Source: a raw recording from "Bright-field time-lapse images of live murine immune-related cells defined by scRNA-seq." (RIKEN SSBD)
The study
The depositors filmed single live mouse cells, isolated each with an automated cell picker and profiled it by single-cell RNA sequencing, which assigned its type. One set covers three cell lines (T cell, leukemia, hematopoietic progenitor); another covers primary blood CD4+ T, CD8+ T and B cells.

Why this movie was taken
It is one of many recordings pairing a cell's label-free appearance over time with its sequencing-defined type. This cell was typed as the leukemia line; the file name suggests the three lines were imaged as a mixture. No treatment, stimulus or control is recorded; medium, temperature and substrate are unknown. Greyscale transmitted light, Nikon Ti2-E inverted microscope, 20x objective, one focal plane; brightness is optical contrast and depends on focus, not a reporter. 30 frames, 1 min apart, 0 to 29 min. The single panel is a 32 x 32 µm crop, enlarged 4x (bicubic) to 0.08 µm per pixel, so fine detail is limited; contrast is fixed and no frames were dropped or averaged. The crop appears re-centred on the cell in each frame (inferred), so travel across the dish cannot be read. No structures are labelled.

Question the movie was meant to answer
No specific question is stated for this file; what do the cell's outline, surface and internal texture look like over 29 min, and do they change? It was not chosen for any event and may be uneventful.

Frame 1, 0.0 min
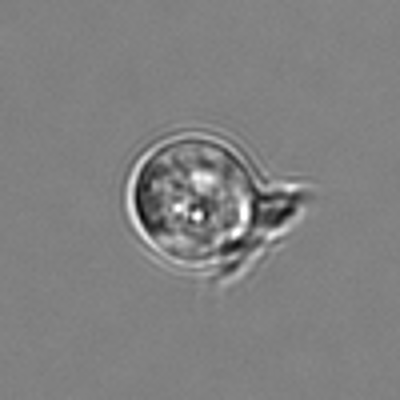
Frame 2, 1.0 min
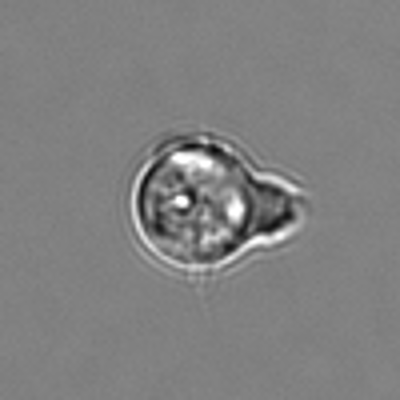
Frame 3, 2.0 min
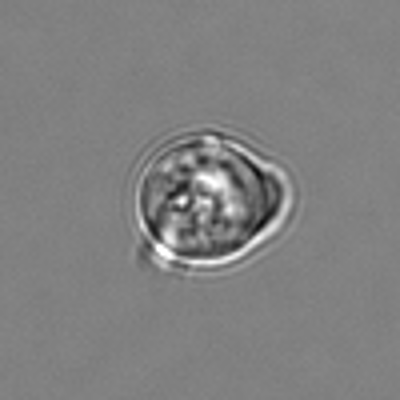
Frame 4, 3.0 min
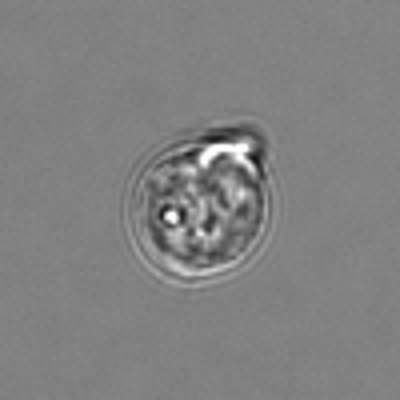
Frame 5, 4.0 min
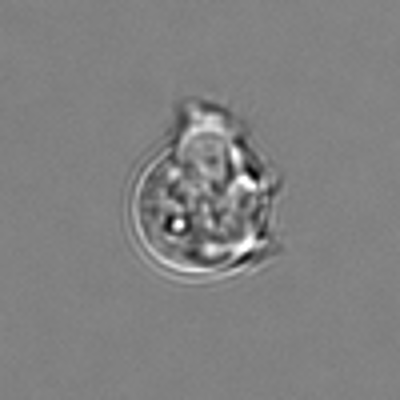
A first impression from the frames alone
The dominant protrusion site may travel about 200° around the cell in one direction over 14 min. Seen: the main site lies on one flank at 0 to 2 min, moves about 45 to 60° by 3 to 8 min, then about 90° at 9 min, further around at 10, 11 and 12 min, and lies roughly opposite its start at 13 to 14 min. By eye the steps nearly all go the same way, then from about 14 to 16 min the direction reverses. The notes describe local shifts and jumps but not this long drift. Established: in other cell types, protrusions or blebs can circulate around a rounded cell ('circus movement'), and actin waves can travel along the cortex. Inference: an excitable actin patch with recovery behind it could creep around the cortex even though each fold lives only 1 to 2 min. The summary's loss of correlation by 3 min does not exclude this, because it compared the same angles and a moving pattern would decorrelate. Caution: I chose the dominant site by eye, secondary sites exist at 4, 9, 10 and 12 min, and one cell gives one path.

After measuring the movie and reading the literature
A cell's protrusion site wanders; circling unproven
In one rounded mouse leukemia cell the place where the edge pushes out stays correlated for only one to two minutes, and although it shifted about 75-80° in one direction during five of the minutes, a steady one-way journey of about 200° around the cell was not established.

The claimed one-way journey of the protrusion site over 14 minutes is not established, and the test that would settle it, fast 3D imaging of the cortex, cannot be run here. Everything positive below concerns one cell.

This leukemia cell stays nearly round while folds, spikes and knobs rise from its edge and vanish. I fitted a circle to the body and mapped rim extension against angle and time. The start on the right and end on the left are real. Between them the site jumps to about 55°, makes an excursion to 95°, stands near 50°, moves smoothly to 125° between 7 and 12 min, is absent at 13 min and reappears near 200°. Two sites coexist in 11 of 30 frames.

The dominant-site path is no better than its own steps with random signs (p 0.11-0.65), nor is its longest run (p 0.535) or best drift (p 0.73). In 2 of 5 segmentation settings its net sign reverses. Other measurements favour travel: the 7-12 min correlation peaks are displaced by +15, +35 and +50°, and the whole outline is biased the claimed way over 0-14 min in 5 of 5 settings, p 0.024-0.042, weakening to 0.064-0.123 after allowing for window choice. The bias then reverses. The scan always finds clean 14-min travel but detects 5-min travel in only 6 of 150 simulations, so short travel remains open.

The site has a short memory: 20-25° between successive minutes against 81-92° shuffled, gone by 3 min. That is no longer than a protrusion's life, so it need not mean that new protrusions arise beside old ones.

A granule stays at 228-236° from 7 to 11 min while the site moves 45 to 120°, arguing against in-plane rotation then; at other times turning is untested.

Directed travel appears in 0 of 3 other leukemia movies. One of 2 T cells gives p 0.015, uncorrected for six movies, on very small extensions. Short memory recurs in 2 of 5 movies, both with long-lived lobes.

Frames are not averaged or projected. Single-plane focus hides out-of-plane protrusions, one-minute sampling can alias separate protrusions into an apparent path, and re-centring hides crawling and steering. Excerpting the first 14 min also favours the claim.

The record reports no such measurement and no paper was found. Continuously shifting protrusive sites are known in Dictyostelium, pseudopod memory likewise. Mechanism here is untested; a wandering, short-lived site remains the likeliest account.

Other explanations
1. Lateral travel of a protrusion-forming zone (wave-like), for several minutes: about 25%. For: displaced peaks at 7-12 min, whole-outline bias in 5 of 5 settings before correction, granule not turning at 7-11 min. Against: corrected p 0.064-0.123, unstable dominant path, gap, reversed later bias, shape changes each minute (hood, stalk, granular knob, flap). Not excluded: the 5-min scan has almost no power.
2. Whole-cell rotation or rolling: about 7%. At 7-11 min a bright granule stays at 228-236°, 2.6-3.3 µm from the centre, while the site goes 45 to 120°: against in-plane rotation then. At 0-3 min the granule is too central to tell, at 3-6 min it moves 190 to 229°, and later it is lost, so turning is open at those times. Texture rotation was uninformative.
3. Steering of a crawling cell: may coexist; untestable because the crop is re-centred. Plate9_79 visibly reorients with its tail knob.
4. Segmentation or focus: about 3% for the protrusions themselves (visible by eye; background SD 1.6-1.9 of 255), but a real cause of the unstable net path.

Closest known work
Nearest opened: PMC3305346 (opened, passages), Dictyostelium: location of protrusive activity shifts continuously; curvature waves at about 35 µm/min in non-adherent cells. Same: lateral shift of the protrusive site. Differs: organism, about 20 times faster than the 1-2 µm/min inferred here, front to back along alternating sides. What would be left as new is slow shifting in a round mouse leukemia cell, which is not established here.
PMC7877599 (opened, passages), Dictyostelium: about 85% of pseudopods in starved cells split from the active front, about 15% arise de novo; about 20 s position memory and about 2 min polarity memory. Same: short memory plus jumps. Differs: crawling, alternating left/right.
PMC3914813 (opened, passages): model of transient lamellipodia; cites protrusions travelling along the perimeter and lateral waves around spreading cells. Differs: flat adherent cells.
PMC3310873 and PMC5614560 (abstract openings only): excitable cortex with memory; HL-60 pseudopods and direction changes.
PMC7028084 (opened, passages): blebbing after Arp3 knockdown in T cells; no circling in the passages.
PMC9337749 (opened): bleb review, no match for circus, circular, travel or rotat.
Circus movement itself was not found in three searches; it is a remembered lead only.

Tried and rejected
Five segmentation settings: the dominant-site net path changes sign, so it was not used as the claim. Vector mean and whole-outline correlation give results more favourable to travel and are reported. Frame shuffling alone was not accepted as evidence of travel because it destroys plain persistence. The earlier reading that new protrusions arise beside old ones was narrowed after the lag test. Sign-flip scan with a 5-min window rejected for lack of power (6 of 150); one p printed as 0.000 for that window is below the attainable minimum of 0.0625 and is rounding, so it was discarded. Texture rotation too ambiguous. Other leukemia movies are weak replicates because tail knobs and non-round bodies distort the circle fit and dominant angle.

